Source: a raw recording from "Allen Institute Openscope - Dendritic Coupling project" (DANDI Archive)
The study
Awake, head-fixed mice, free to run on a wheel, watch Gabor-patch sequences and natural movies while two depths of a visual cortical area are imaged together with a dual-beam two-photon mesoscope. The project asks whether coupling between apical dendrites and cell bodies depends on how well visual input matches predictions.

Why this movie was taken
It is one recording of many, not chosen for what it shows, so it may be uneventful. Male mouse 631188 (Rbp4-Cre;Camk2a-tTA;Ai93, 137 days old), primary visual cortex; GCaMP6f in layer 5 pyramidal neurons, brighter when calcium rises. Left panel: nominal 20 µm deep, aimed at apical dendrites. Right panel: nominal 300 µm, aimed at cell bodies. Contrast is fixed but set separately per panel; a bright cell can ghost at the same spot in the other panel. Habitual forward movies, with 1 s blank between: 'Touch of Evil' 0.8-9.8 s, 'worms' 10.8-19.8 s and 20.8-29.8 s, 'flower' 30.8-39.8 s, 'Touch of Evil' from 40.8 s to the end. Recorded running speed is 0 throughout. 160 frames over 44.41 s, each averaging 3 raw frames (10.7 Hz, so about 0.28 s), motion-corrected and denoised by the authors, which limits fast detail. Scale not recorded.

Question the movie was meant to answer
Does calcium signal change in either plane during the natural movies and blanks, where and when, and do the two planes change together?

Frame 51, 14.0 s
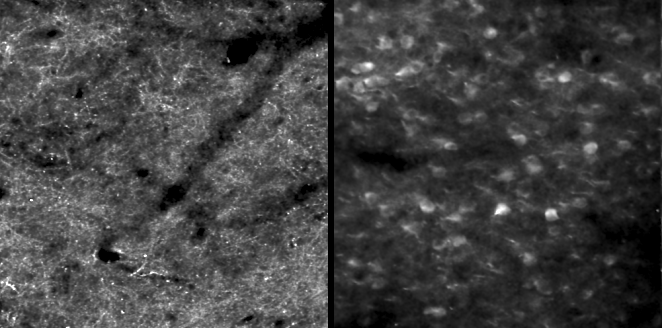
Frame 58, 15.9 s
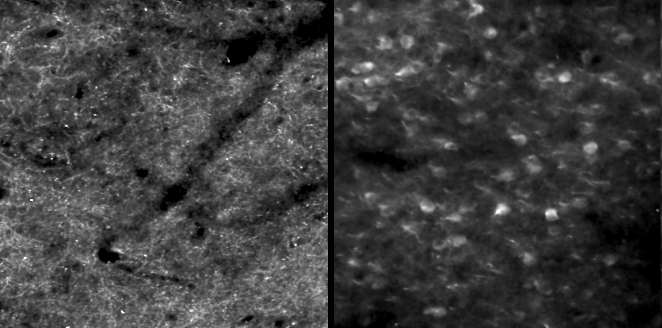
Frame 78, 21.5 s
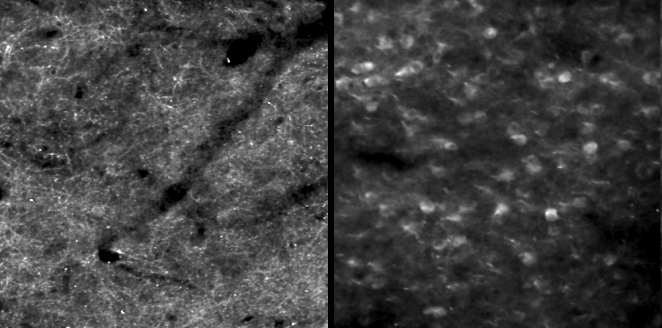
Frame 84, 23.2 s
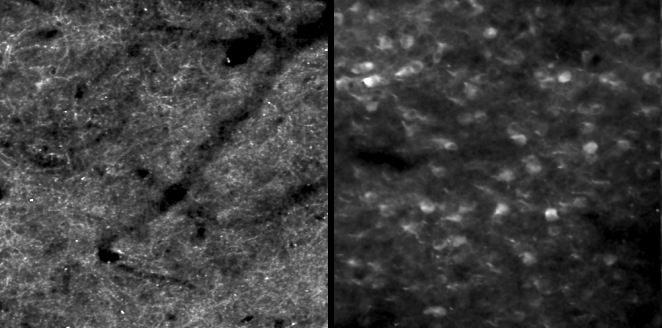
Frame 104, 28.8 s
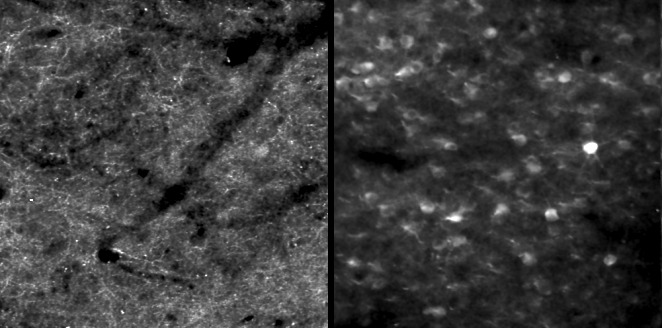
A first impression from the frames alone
A compact deep profile brightens at nearly the same point in both 'worms' showings. Frames: a small round profile lights at 14.2-15.1 s (3.4-4.3 s into the first showing). A profile at the same field position is again brighter, more weakly, at 25.1 s (4.3 s into the second), and looks near baseline in the sampled frames between 16 and 24 s. The notes missed the repeat and concluded that 'worms' gave little locking. Inference: it may be an apical trunk cut end-on or a small soma tuned to a feature of this clip. Tuft branches toward the upper edge rose with it the first time, so it could be a trunk-tuft pair. Two showings cannot exclude chance, and the weaker second response could be adaptation.

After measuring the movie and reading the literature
Two V1 profiles repeat at one film moment
In one mouse's visual cortex, three of the 15 layer 5 profiles that lit up 3 to 5 seconds into a film clip did so again when it was replayed, and two of them, matched by position, did so once more 15 days later.

Untested first: the claim needs averaging over all 'worms' presentations and eye tracking. Neither is possible here, so a visual cause is inferred.

The observation holds. Deep profile P1 is silent for 44 s except twice: dF/F 4.1 at 3.6 s into the first 'worms' showing and 1.2 at 4.2 s into the second, with nothing above 0.18 otherwise. Position agrees within 0.6 px and the panel is still. P2 and P3, which the reader missed, behave alike; P3 was larger the second time, so weakening is not general. But these are the exceptions: 3 of 15 sites active at 3.0-4.9 s of showing 1 repeated, and 2 of 15 under a stricter threshold.

The strongest test came from the same mouse's V1 field 15 days later, which aligns well (r 0.68). At the places predicted for P1 and P2 the clip's largest signals come 3.9 and 4.2 s into 'worms'. None of 8,839 displaced alignments did this for both. The two covary, so they are not independent, and P1 also responded more weakly late in that clip and to 'flower'. Most early-worms events did not recur: 3 of 19 did, one marginally. The matched-site population test was not significant (p=0.22).

Site-identity shuffles, which keep population bursts, put same-clip pairs above chance in three of three other movies with close repeats: strongly in LM deep and in a running mouse, weakly in rec_15984760, where some different-clip controls also passed. The main movie's deep plane did not pass (3 vs 1.4, p=0.15), and its tuft result vanished with coarser merging. So the notes' view that 'worms' gave little locking across this field is roughly right.

The interpretation needs trimming. P1 looks small here, but the matched object later is a ring-shaped body, so a soma cut near its edge is likelier than a trunk. The proposed tuft partners rose with event 1 (0.58-0.99) and barely with event 2 (0.04-0.12). Crosstalk is too weak to make the deep signal, and averaging or denoising cannot make events recur at a clip time across sessions.

This is ordinary for mouse V1. The nearest known result, movie episodes fixed in time but variable in gain over weeks, was reported in L2/3 (PMC8397750); drifting movie responses including L5 are in PMC8397766. The record reports none of this and no dedicated paper was found. What is left is two more examples, in layer 5.

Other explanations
1. Chance coincidence, about 7%. For: P1-P3 were picked after looking, the 3.3-4.8 s window too; most sites did not repeat. Against: 0 of 8,839 displaced alignments; 20 of 252 later sites peak in that window. P1 and P2 correlate (r 0.86-0.89), so they are not two independent successes.
2. Population burst, arousal or stimulus-locked eye movement, about 6%. For: panel medians do rise slightly in event 1 (deep 0.084 to 0.092, tuft 0.171 to 0.194). Against: in event 2 they barely move; identity shuffles keep bursts; tuft spots active in event 1 were near baseline in event 2. Eye data unavailable.
3. Motion, focus, crosstalk or processing, under 2%. Against: shift at most 0.05 px; same-spot superficial signal only about 0.15 dF/F against 1.2-4.1 deep. The 3-frame averaging and the authors' denoising limit timing and could smooth shape, but cannot place events at the same clip time in two sessions. The excerpt does limit the repeat count.
4. P1 and P2 belong to one neuron, about 10% as structure; it would make this one cell. For: r 0.86-0.89. Against: different peak times (25.0, 25.5 s) and two separate bright profiles later.
5. P1 with the upper-edge branches as trunk-tuft pair, about 5%: branches did not follow in event 2. Amplitude-dependent tuft loss is possible and untested.
6. Wrong cell match across days, about 5% for P1, 15% for P2 (runner-up 0.57).

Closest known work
Nearest: PMC8397750 (opened, passages): V1 L2/3 neurons, 30 repeats of a movie per session over weeks; sparse episodes 'stable in time but unstable in gain across weeks'. Same: fixed clip time, varying size, persistence over days. Differs: L2/3, GCaMP6s, many repeats; here L5, GCaMP6f, three showings. Left as new: only that two L5 profiles in this dataset show it.
PMC8397766 (opened, passages): chronic V1 movie responses gain and lose peaks over weeks; recordings include L2/3, L4 and L5. Consistent with our 16 of 19 that did not recur, though single showings cannot separate drift from unreliability.
PMC10619982 (opened, passages): 97% of V1 units movie-tuned with 'movie-fields', also in immobile mice. Spikes, population survey.
PMC6974354 (opened, passages): L5 tuft and soma highly coupled, about 40% of somatic events attenuate before the tuft; gratings and darkness.
PMC10860604 (opened, passages): predecessor dataset, Gabors.
PMC7018721 (abstract only): sparse, reliable responses to natural images in V1.

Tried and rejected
First event detector missed P1 and P2 as matched pairs; replaced. Site-wise segment correlations showed almost nothing in the deep plane (mean r 0.03; z 0.9). Whole-clip lag z-scores were mostly negative for sparse traces and were dropped. Unclustered tuft test gave z=6 but 2.4-2.8 once correlated branches were merged. Aligning the LM field to V1 gave only r 0.21, as it should. No upper-edge branch rose in both events. Cross-session 'flower' test (6 vs 2.55, p=0.02) is one of nine comparisons, suggestive only. Added at review: counts of non-repeating sites and the displaced-alignment control.

